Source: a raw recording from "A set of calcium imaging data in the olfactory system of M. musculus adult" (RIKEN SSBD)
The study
In vivo two-photon calcium imaging at several levels of the adult mouse olfactory system, comparing activity during nasal airflow and during odors at several dilutions. Many recordings are narrow strips scanned at about 28 Hz to follow single sniff cycles.

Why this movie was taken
It is one trial of a concentration series that also includes blank, weaker 'Pna' and octylamine trials. A living, tracheotomized mouse received 'Pna' (probably phenethylamine) 1:100; name and dilution are inferred from the file label. GCaMP3 (brighter when calcium rises) reports mitral/tufted cells, inferred to be their dendrites in glomeruli. Artificial sniffing: one cycle per 0.6 s (inferred). Odor onset was not recorded; about 55 s is an inference, and the offset is unknown. Both panels show the same 509 x 24 µm strip, 0.66 µm per displayed pixel. Top: fluorescence (gray). Bottom: dF/F against the 48-53 s mean, 4 µm blur; black no change, red +30%, yellow +80%, white +150% or more, blue -25%, cyan -50%. The 207 frames, 0.106 s apart (each the mean of 3 scans), cover 48.0-69.8 s of a 73 s recording. No motion or bleaching correction; detector offset not subtracted.

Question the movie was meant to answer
Does fluorescence change along the strip during the trial, and if so where, when, in which direction, and with any relation to the sniff cycle?

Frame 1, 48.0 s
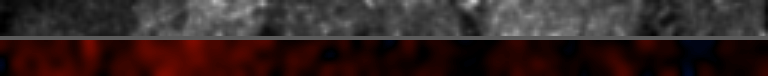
The strip most likely crosses several glomeruli of the olfactory bulb, where sensory axons expressing the same odorant receptor converge onto the apical dendrites of mitral and tufted cells. GCaMP3 in those dendrites brightens as calcium enters during synaptic excitation and spiking, while periglomerular and short-axon interneurons, which are unlabelled here, restrain them. The patches of textured neuropil, the clearest about 80-100 µm wide, fit glomeruli in size, and the dark gaps between them are probably periglomerular cell bodies or vessels. Resting brightness reflects indicator level and focal depth as well as calcium, so a brighter patch need not be more active.

Because the mouse breathes through its trachea, nasal airflow is set by the artificial sniff. Airflow alone can drive some sensory neurons, mechanically or through ambient odor, so the trial asks what probable phenethylamine at 1:100 adds, and in which glomeruli.

The bulb is now in its presumed pre-odor state. The dendrites toward one end, especially in the first bright patch, sit modestly above their 48-53 s mean, by up to roughly 25%, while most others are near it. That could be a sniff-locked or spontaneous calcium rise, or slow drift or movement; one frame cannot tell.

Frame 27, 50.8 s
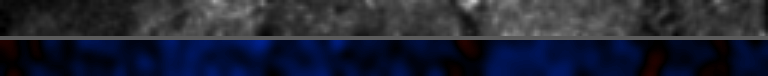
The mitral and tufted dendrites are rising and falling around rest about every 0.6 s, with no lasting response yet. Calcium peaks at 48.0, 48.6, 49.2, 49.8 and 50.4 s, falls between these moments and is low again now, with swings of roughly 5-10% either side of the mean in the bright patches. This regular return argues against the slow drift I suggested earlier.

The period is that of the inferred artificial sniff, which drives nasal air separately from tracheal breathing. Each airflow pulse probably excites sensory axons feeding several glomeruli, and dendritic calcium partly clears before the next. In other work, GCaMP3 releases calcium with a half-time near 0.13 s at 37 °C (PMC4630588), so it would blunt such a rhythm but can follow it.

The bright patches and the dim tissue beside the first patch rise nearly together, and the middle neuropil leads by about 0.06 s. The dark gap and the far-end neuropil barely follow, so a uniform brightness change is unlikely. Sideways tissue movement is only about 0.1 µm, though small depth shifts with each pulse could still contribute.

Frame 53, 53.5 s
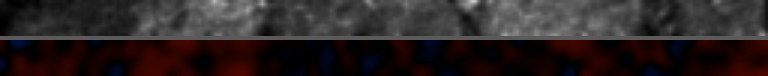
The mitral and tufted dendrites are still cycling around their resting calcium, with no sustained rise that would suggest the odor has arrived. The bright patches peak at 51.0, 51.6, 52.2, 52.8 and 53.4 s and dip at 51.4, 51.9, 52.5 and 53.2 s. Every inferred sniff therefore brings one rise and one fall, which supports airflow-driven excitation followed by partial calcium clearance.

The far-end neuropil keeps a different time. It is up by about 4-7% at 51.5, 52.0 and 53.2 s, when the bright patches are low, and is about 0.24 s out of step with them. The same offset appears in the blank trial, so its receptor axons probably respond to a different part of the sniff. Glomeruli with different receptor inputs can differ in sniff strength and timing; this one is also weaker, at less than half the swing of the first patch.

Small depth shifts remain possible, but shared movement alone would not readily give neighboring glomeruli opposite phases.

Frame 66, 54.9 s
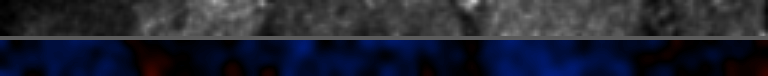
The mitral and tufted dendrites show no sustained calcium rise just before the inferred odor onset; they are still following the 0.6 s sniff. The first bright patch peaks at 53.5, 54.0 and 54.6 s, and most of the strip dips at 53.7-53.8, 54.3 and 54.9 s. The cycles vary: the 54.0 s peak is weak, and at 54.9 s the first patch stays near rest while the broad patch sinks to about 9% below it.

The far-end neuropil is raised by about 5% at 53.7-53.8 s while its neighbors are low, the timing it showed earlier, but it is flat near rest through the later dips. Its airflow drive is therefore weak and comes and goes, as might happen if few of its sensory axons respond to air alone.

The broad drop within about 0.2 s is steep but not too fast for GCaMP3, whose calcium release has a half-time near 0.13 s at 37 °C (PMC4630588). Sideways movement is too small to explain it; a sniff-linked depth shift could add to it.

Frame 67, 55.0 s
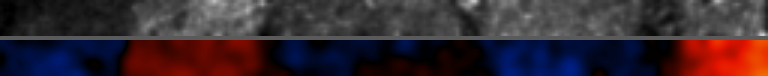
Two groups of mitral and tufted dendrites are probably beginning an odor response, with sensory axons releasing glutamate and calcium entering their tufts. Within one 0.106 s step, the far-end neuropil climbs from near rest to about 30% above its mean, up to 50% in places, several times any earlier fluctuation, and the first bright patch rises more modestly across its whole width, to about 12%.

Both rises stop near the neuropil borders, while the middle stays near rest and the broad patch remains about 8% below it. That pattern fits separate glomeruli with different receptor inputs. The texture brightens in place, so movement or defocus explains this step poorly.

The broad patch was already low at 54.9 s, so it gives no evidence of odor-evoked inhibition. The same holds for the dim tissue beside the first patch, now about 6% below rest. The timing matches the inferred onset. The first patch's rise alone could be an unusually strong sniff response, but the far end's is much too large for that; persistence will show whether both are odor responses.

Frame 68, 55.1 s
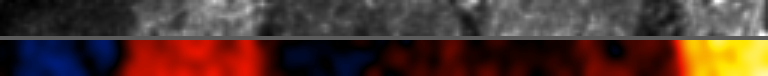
The mitral and tufted dendrites of two presumed glomeruli are still loading calcium, so this is now very likely an odor response. The far-end neuropil climbs from about 30% to about 80% above its mean, roughly ten times any earlier fluctuation, while the first bright patch doubles to about 24%, more than twice its earlier peaks. Sensory axons are probably still releasing glutamate, with dendritic spiking and GCaMP3's own rise time shaping the climb.

Both groups rise over the same two steps but by different amounts. That would fit one odor pulse reaching receptors of different sensitivity, though resting calcium and indicator level also scale dF/F. The far-end response stops sharply at the dark gap, as expected at a glomerular border, and the size of the rise makes defocus an unlikely main cause.

The broad patch jumps from about 8% below its mean to 4% above it. That step is larger than any before the odor, so recruitment may be starting, although the level itself is still within earlier fluctuations. The dim tissue beside the first patch stays about 7% below rest, slightly lower than any earlier trough. The climb has lasted less than one inferred sniff, so persistence is untested.

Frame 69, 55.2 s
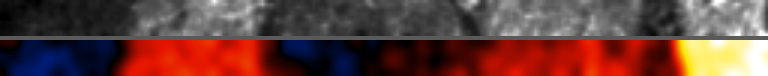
The mitral and tufted dendrites of the far-end glomerulus are still loading calcium, now for a third step, reaching about 125% above their mean with little sign of slowing. Receptor axons are probably still driving them, although GCaMP3's lag means that calcium entry itself could already be easing. The first bright patch gains less, reaching about 30%, so its climb is flattening while the far end's continues. That difference fits weaker drive or stronger local inhibition, neither of which is measured here.

The broad patch now joins, jumping from about 4% to 22% above its mean as its texture brightens in place, more than twice its largest earlier peak. The moment is the usual high phase of the sniff, so airflow adds to it, and in the blank trial this patch also rises by up to 13-20% in the sniffs after 55 s. In two weaker trials of the same odor it reaches 50% or more, so at least part of the present rise is probably odor input.

The dim tissue beside the first patch stays about 6% below rest at a phase when it usually rises, the first hint that it is being held down. The middle neuropil stays near rest.

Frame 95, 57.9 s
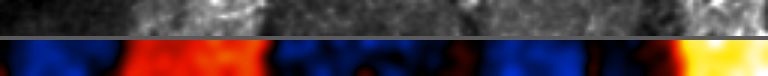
The mitral and tufted dendrites of the two activated glomeruli hold high calcium across more than four inferred sniffs, while other dendrites are held down, so the odor is now sorting glomeruli into excited and suppressed. The far-end group reaches the top of the scale by 55.8 s and eases to about 106% now, lower than its 135% at the same phase at 56.1 s, as receptor adaptation or feedback inhibition would produce. The first bright patch peaks at about 50% around 56.4 s and, now in a sniff trough, is at about 30%, also below 56.1 s.

The broad patch's larger part is first excited, by about 27% and then 19% in two successive sniffs, barely rises at 56.4 s, and from 56.7 s falls below rest, now by 13%. A sharp border separates its smaller part, which returns only to near rest, so it probably holds two glomeruli.

The dim tissue beside the first patch stays 7-11% below rest throughout and loses its sniff rhythm, which the blank trial keeps. Inhibition through short-axon or periglomerular cells could silence it; in other mice, stronger excitation goes with deeper suppression of other mitral/tufted glomeruli (PMC11908152). Reduced sensory-axon input is also possible.

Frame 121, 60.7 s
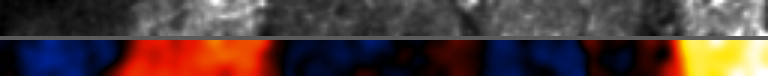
The mitral and tufted dendrites of the two activated glomeruli remain strongly excited, with a 0.6 s sniff rhythm riding on sustained calcium. Both groups peak at 58.2, 58.8, 59.4, 60.0 and 60.6 s, and dip between, so each airflow pulse probably renews receptor input while calcium clears only partly before the next.

The peaks are slipping: the far end goes from about 134% at 58.2 s to 117% at 60.6 s, and the first bright patch from about 47% to 40%. Receptor adaptation or growing feedback inhibition could explain it. In another imaging study, decline under a 30 s odor was traced mostly to the sensory neurons (PMC4585128).

The dim tissue beside the first patch stays about 7-10% below rest and remains almost flat while its neighbor swings by nearly 20%. Sniff-locked movement should shake both, so the rhythm is probably neural and has been suppressed here. The broad patch's larger part still ripples weakly, lagging the first patch by about 0.07 s, but stays below rest even at its peaks. That fits suppression, though in the blank trial this patch's baseline wandered by about 10% upward over the same seconds. Its smaller neighbor merely fluctuates around rest.

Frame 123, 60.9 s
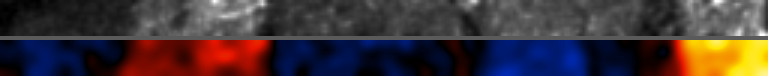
The mitral and tufted dendrites of the activated glomeruli are in the falling part of a sniff cycle, as calcium clears faster than receptor input replaces it. Within 0.2 s the far-end group eases from about 109% to 73% above its mean, and the first bright patch drops from roughly 35% to 19%. Both are lower than at the same phase at 57.9 s, and the far end is also well below its trough of one sniff earlier, so the sustained response is waning. Adaptation or feedback inhibition remains likely, and fading odor is possible because its offset is unknown.

The two halves of the first patch, on either side of a faint dark gap, lose similar amounts, about 14-17 points. The outer half simply starts from a lower level. They have kept the same sniff timing throughout, so one glomerulus with unevenly driven tufts explains this as well as two.

The dim tissue beside it moves the other way, easing from about 9% to 5% below rest, perhaps as its suppression begins to lift. The broad patch's larger part sinks to about 13% below rest and the middle neuropil dips by a few percent, as in an ordinary sniff trough.

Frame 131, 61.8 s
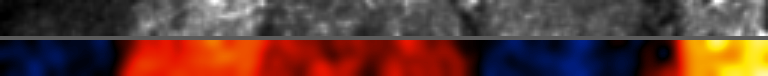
The mitral and tufted dendrites of the middle neuropil rebound from a mild, sniff-blunted state. During the odor they had sat about 3-4% below rest with a rhythm roughly half its usual size. They now rise to about 5% with the sniff at 61.1 s, return near rest by 61.4 s, then climb to about 19% by 61.8 s. The second rise stops at the dark gap beside the broad patch, whose larger part stays below rest, so a uniform brightness change is unlikely. Release from inhibition or a rebound would explain it; late receptor recruitment could too. In the blank trial this neuropil rises much less at this time.

The first patch is high at 61.2 and 61.8 s, one inferred sniff apart, with a dip at 61.4 s between them, which directly supports airflow-renewed input. Its second high, around 37%, is no weaker than the first, so its decline has at least paused. The far-end glomerulus has lost about a third of its response, peaking at 77% and 75% in these sniffs against 117% at 60.6 s. In two weaker trials of the same odor it also starts falling near 61 s, as if the odor supply is ending rather than the receptors adapting.

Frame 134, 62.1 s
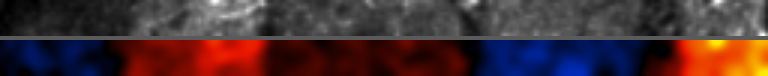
The mitral and tufted dendrites are in another sniff trough, clearing calcium faster than airflow-renewed input replaces it. The first bright patch falls from about 37% to 20% above its mean over 0.3 s. Its outer half is the lower throughout, but both halves lose nearly the same amount and keep the same timing, so they may well share one receptor input.

The middle neuropil's rise fades step by step from about 19% to 7%. It stays above rest at a phase when it was about 5% below rest at 60.9 s, so its whole level has shifted up, which favors a rebound, disinhibition or late recruitment over an ordinary sniff alone.

At this matched phase the first patch is no weaker than at 60.9 s, whereas the far-end glomerulus is lower, at about 50% against 73%. Glomerulus-specific adaptation or feedback inhibition could cause this selective decline. However, the far end begins falling at nearly the same time in two weaker trials of this odor, so a waning odor supply, to which its receptor may be more exposed, is at least as likely. The broad patch's larger part returns to about 12% below rest, no deeper than before.

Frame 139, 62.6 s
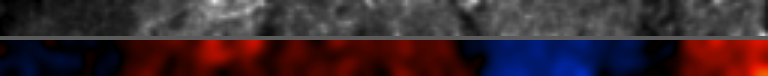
The mitral and tufted dendrites of the two strongly activated glomeruli are losing their drive, while the middle neuropil is excited again and the dim tissue beside the first patch is released. The far-end group falls at every step from about 50% to 19% above its mean, without recovering at the sniff's usual high phase, as if calcium is clearing with little renewed input. The first bright patch regains only about 20% at 62.4 s, against roughly 37% one sniff earlier, then sinks to about 10%. Both groups now fade together, so an ended or waning odor looks likely, though adaptation or feedback inhibition could still contribute.

The middle neuropil climbs to about 20% by 62.3-62.4 s and returns to 9%, one inferred sniff after its last rise. This recurrence supports airflow-timed excitation, perhaps through release from inhibition or rebound as the others weaken.

The dim tissue, 5% below rest at 62.1 s, is back near rest by 62.4 s. Its release as its excited neighbor fades is what withdrawal of lateral inhibition would look like. The broad patch's larger part stays about 8-14% below rest, so release is not general.

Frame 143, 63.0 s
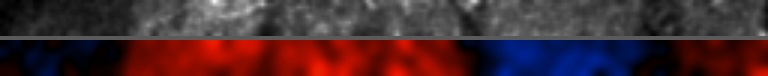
The mitral and tufted dendrites of the middle neuropil are driven by a third strong sniff in a row, while the far-end glomerulus keeps losing calcium. The middle dips to about 7% above its mean at 62.7 s and regains 20% by 62.9-63.0 s, about 0.6 s after its last peak. It now matches the first patch, which supports disinhibition, rebound or late recruitment.

The first patch's outer half falls to rest and its inner half to about 7% at 62.7-62.8 s, then the whole patch rebounds to about 18%, slightly after the middle. That swing resembles pre-odor sniffing, so its sustained odor component may be nearly gone, leaving mainly airflow drive. Its peak is about as high as at 62.4 s, but its average over a sniff has fallen by more than half since 62.1 s, so both strong groups have indeed been fading.

The far-end group slides to about 9% without a sniff rebound, as if its receptor input has lapsed or is being suppressed. The broad patch's larger part stays 12-15% below rest.

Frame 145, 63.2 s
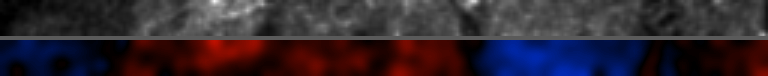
The mitral and tufted dendrites are entering the next sniff trough, with calcium clearing faster than airflow renews their input. The middle neuropil falls over two steps from about 19% to 8% above its mean, and the first patch to about 11% in its inner half and 5% in its outer half. Each half loses about 10 points, so they fall together and only their levels differ.

One sniff earlier, at 62.6 s, the middle was about as high, at 9%. It is therefore no longer gaining, but its average over each sniff is still about 14% above rest, so a steady raised component persists beneath the rhythm. The far-end glomerulus, about 19% then, is now at about 4%, so its odor response is nearly over.

The middle loses over half its signal in 0.2 s. That is steep, but GCaMP3 releases calcium with a half-time near 0.13 s at 37 °C (PMC4630588), so falling calcium can account for much of it. The dim tissue beside the first patch and the broad patch's larger part, now 14% below rest, dip at the same time. A shared sniff trough explains this, so the dip is weak evidence for fresh inhibition.

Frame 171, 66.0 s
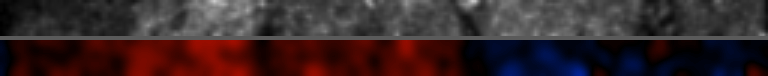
The mitral and tufted dendrites are settling back toward resting calcium, and the odor response appears to be over. The far-end glomerulus slides from a few percent above its mean to rest by 64.2 s, then to about 2-4% below it through 66.0 s. It shows almost no sniff rhythm at any phase, weaker than before the odor, so its airflow drive may be depressed too.

The first patch still swings every 0.6 s, from near rest at 65.0 s to about 14% now, much like its peaks at 63.6 and 64.2 s, so airflow drive outlasts its odor component. The middle neuropil's peaks shrink from 18% at 64.2 s to about 10% now. Its raised level is therefore probably transient, as would fit a rebound or temporary disinhibition.

The dim tissue beside the first patch, suppressed during the odor, overshoots to about 3-5% above its mean on average. Its sniff rhythm has returned but now leads the first patch by about 0.14 s instead of rising nearly with it, so recovery from inhibition may have shifted its timing. The broad patch's larger part recovers from about 12% to 8% below rest on average. That fits waning inhibition and argues against bleaching as the main cause, though not against reversible drift.

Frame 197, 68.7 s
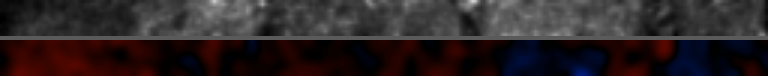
The mitral and tufted dendrites are now mostly following airflow, with no return of the odor response. The first bright patch peaks at about 15-20% above its mean at 66.6, 67.2, 67.8 and 68.4 s and falls to near rest or a few percent above it between peaks and again now. These swings fit the inferred 0.6 s sniff. The middle neuropil cycles more weakly, peaking at about 10%, so its late rise has subsided but its airflow drive has not.

The far-end glomerulus stays about 2-4% below rest at nearly every phase, its pre-odor rhythm still missing. The two weaker trials end with it low as well, while in the blank it ends raised, so this lasting depression probably follows the odor: its receptor axons may be adapted or its dendrites inhibited. The persistently raised spot in the nearby dark gap also appears in the blank trial and so is not an odor effect; slow drift is a likely cause.

The broad patch's larger part moves from about 8% below rest at 66.9 s to 2% below at the same phase now, and touches rest at 67.2 and 68.3 s, consistent with suppression lifting. The dim tissue beside the first patch sits about 6% above its mean and rises ahead of that patch, so its sniff timing still differs.

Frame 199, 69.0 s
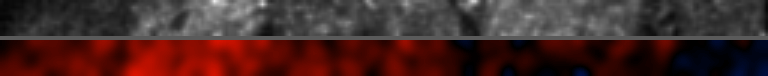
The mitral and tufted dendrites of the first patch and middle neuropil are excited by another airflow pulse, with no sign of renewed odor drive. The middle rises first, from near rest to about 8% above its mean at 68.8 s and 10% now. The first patch makes most of its climb in the last step, reaching about 20% across its width. The same lead, roughly 0.06 s, was already present before the odor and in the blank trial, so it is a lasting property of these glomeruli, probably a difference in the sniff latency of their receptor axons. The dim tissue beside the first patch was already raised and stays at about 11%.

The broad patch's larger part returns to about 4% above rest. At this phase it was 12% below rest at 63.0 s and 5% below at 66.0 s, so this recovery strengthens the case for suppression lifting after the odor. Slow baseline drift could contribute, since this patch also wanders in the blank trial.

The far-end glomerulus stays slightly below rest, still without visible airflow drive.

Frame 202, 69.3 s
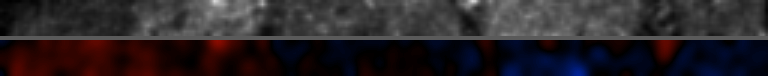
The mitral and tufted dendrites are in another sniff trough, with calcium clearing as the airflow drive lapses. The middle neuropil leads the fall, dropping from about 10% above its mean to rest. The first patch holds most of its signal until 69.1 s, then slides to about 5%. The middle also led the rise, so the lead now spans the whole cycle, which supports different sniff latencies in their receptor inputs.

The first patch's two halves fall together, as they have in earlier troughs, which fits a shared receptor input. The dim tissue beside it stays about 5-8% above its mean and is already turning upward while the patch is still falling, again ahead in the sniff.

The broad patch's larger part drops from about 4% above rest to 4% below, with its lowest parts deeper. This is close to its 2% dip one sniff earlier, at 68.7 s, and much shallower than its troughs soon after the odor, so its recovery still holds, with the ordinary sniff swing on top. The far-end glomerulus stays slightly below rest, with no renewed odor drive.

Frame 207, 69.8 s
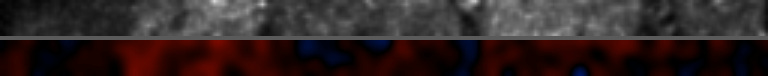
The mitral and tufted dendrites receive one more airflow pulse, again in sequence. The middle neuropil rises first, to about 10% above its mean at 69.5 s. The first patch, near rest at 69.4 s, reaches about 16% at 69.6-69.7 s as the middle already fades, and both are falling now. This repeats the lead of the last sniff, supporting different input latencies.

The far-end neuropil reaches at or just above rest at 69.7-69.8 s, so weak airflow drive may be returning, though the change is within noise. The broad patch's larger part stays about 4-6% above rest, as expected if suppression has lifted, but slow drift is not excluded.

Across the trial, the far-end and first-patch dendrites carried an odor excitation lasting about six seconds. The broad patch's larger part was excited for two sniffs and then probably suppressed, the dim tissue beside the first patch was suppressed and lost its rhythm, and the middle rebounded as the excitation faded, all over a 0.6 s sniff rhythm. The blank trial keeps the rhythm but shows neither the strong excitation nor the dim tissue's suppression, so odor is the likely cause of these; the broad patch's smaller changes resemble its drift in the blank and remain less certain.

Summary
In olfactory glomeruli, sensory axons excite mitral and tufted dendrites while local interneurons restrain them. GCaMP3 reports the resulting dendritic calcium, which here rose and fell about every 0.6 s before 55 s, the period of the artificial sniff. Sideways movement was only about 0.1 µm, so most of this rhythm is probably airflow-driven activity.

At 55.0 s, close to the inferred odor onset, the far-end dendrites began loading calcium, reaching about 80% above their mean at 55.1 s, 125% at 55.2 s and the top of the scale by 55.8 s. The first patch rose less, peaking near 50% around 56.4 s. Both stayed high until about 61 s with sniff-timed swings. The broad patch's larger part rose by 20-27% for two sniffs, then fell below rest from 56.7 s. The dim tissue beside the first patch stayed 7-10% below rest and lost its sniff rhythm, so it was probably inhibited. The middle neuropil, slightly low during the odor, rebounded to about 20% from 61.8 s, sniff by sniff.

The far-end response fell from about 60.8 s and was nearly gone by 63.2 s, while the dim tissue recovered by 62.4 s. The end of the odor is the simplest explanation. By 69.8 s mainly sniff-timed activity remained.

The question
Yes, fluorescence changes along the strip, and the movie shows where, when and in which direction clearly. The far end and first patch rise from 55.0 s. The dim end falls at the same time, and the broad patch's larger part rises briefly and then falls. At 61.8 s the middle is raised, and by 63.2 s the far end has nearly returned to rest.

The sniff relation is also clear in period: most of the strip repeats every 0.60 s before, during and after the response, with the middle about 0.06 s ahead of the first patch and the far end out of step before the odor. Airflow was not recorded, so the exact sniff phase is unknown. The blank trial keeps the rhythm without the strong excitation or the dim tissue's drop, and two weaker trials of the same odor repeat both. Small depth shifts and slow drift of about 10% in the broad patch limit the smaller claims.

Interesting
1. The dim tissue beside the first patch loses calcium and its sniff rhythm while its neighbor is excited. The same tissue brightens strongly to octylamine in another trial, so it can respond. I am confident of the drop, which recurs in the weaker trials. Lateral inhibition through short-axon or periglomerular cells is likely; in other mice, stronger excitation goes with deeper suppression of other mitral/tufted glomeruli (PMC11908152). Imaging sensory-axon calcium, and blocking GABA receptors locally, would separate inhibition from lost input.

2. The broad patch's larger part is excited for only two sniffs before falling below rest, yet in the two weaker trials of the same odor it stays excited for several seconds. Stronger odor may therefore recruit inhibition sooner. I am moderately sure; repeated trials in mixed order would test it.

3. The middle rebounds as the others fade, and the far end stays slightly below rest without its pre-odor rhythm, while the first patch still follows sniffs. Disinhibition and lasting receptor adaptation are possible causes. Both are tentative; varying odor duration with recorded airflow would test whether they follow odor offset.

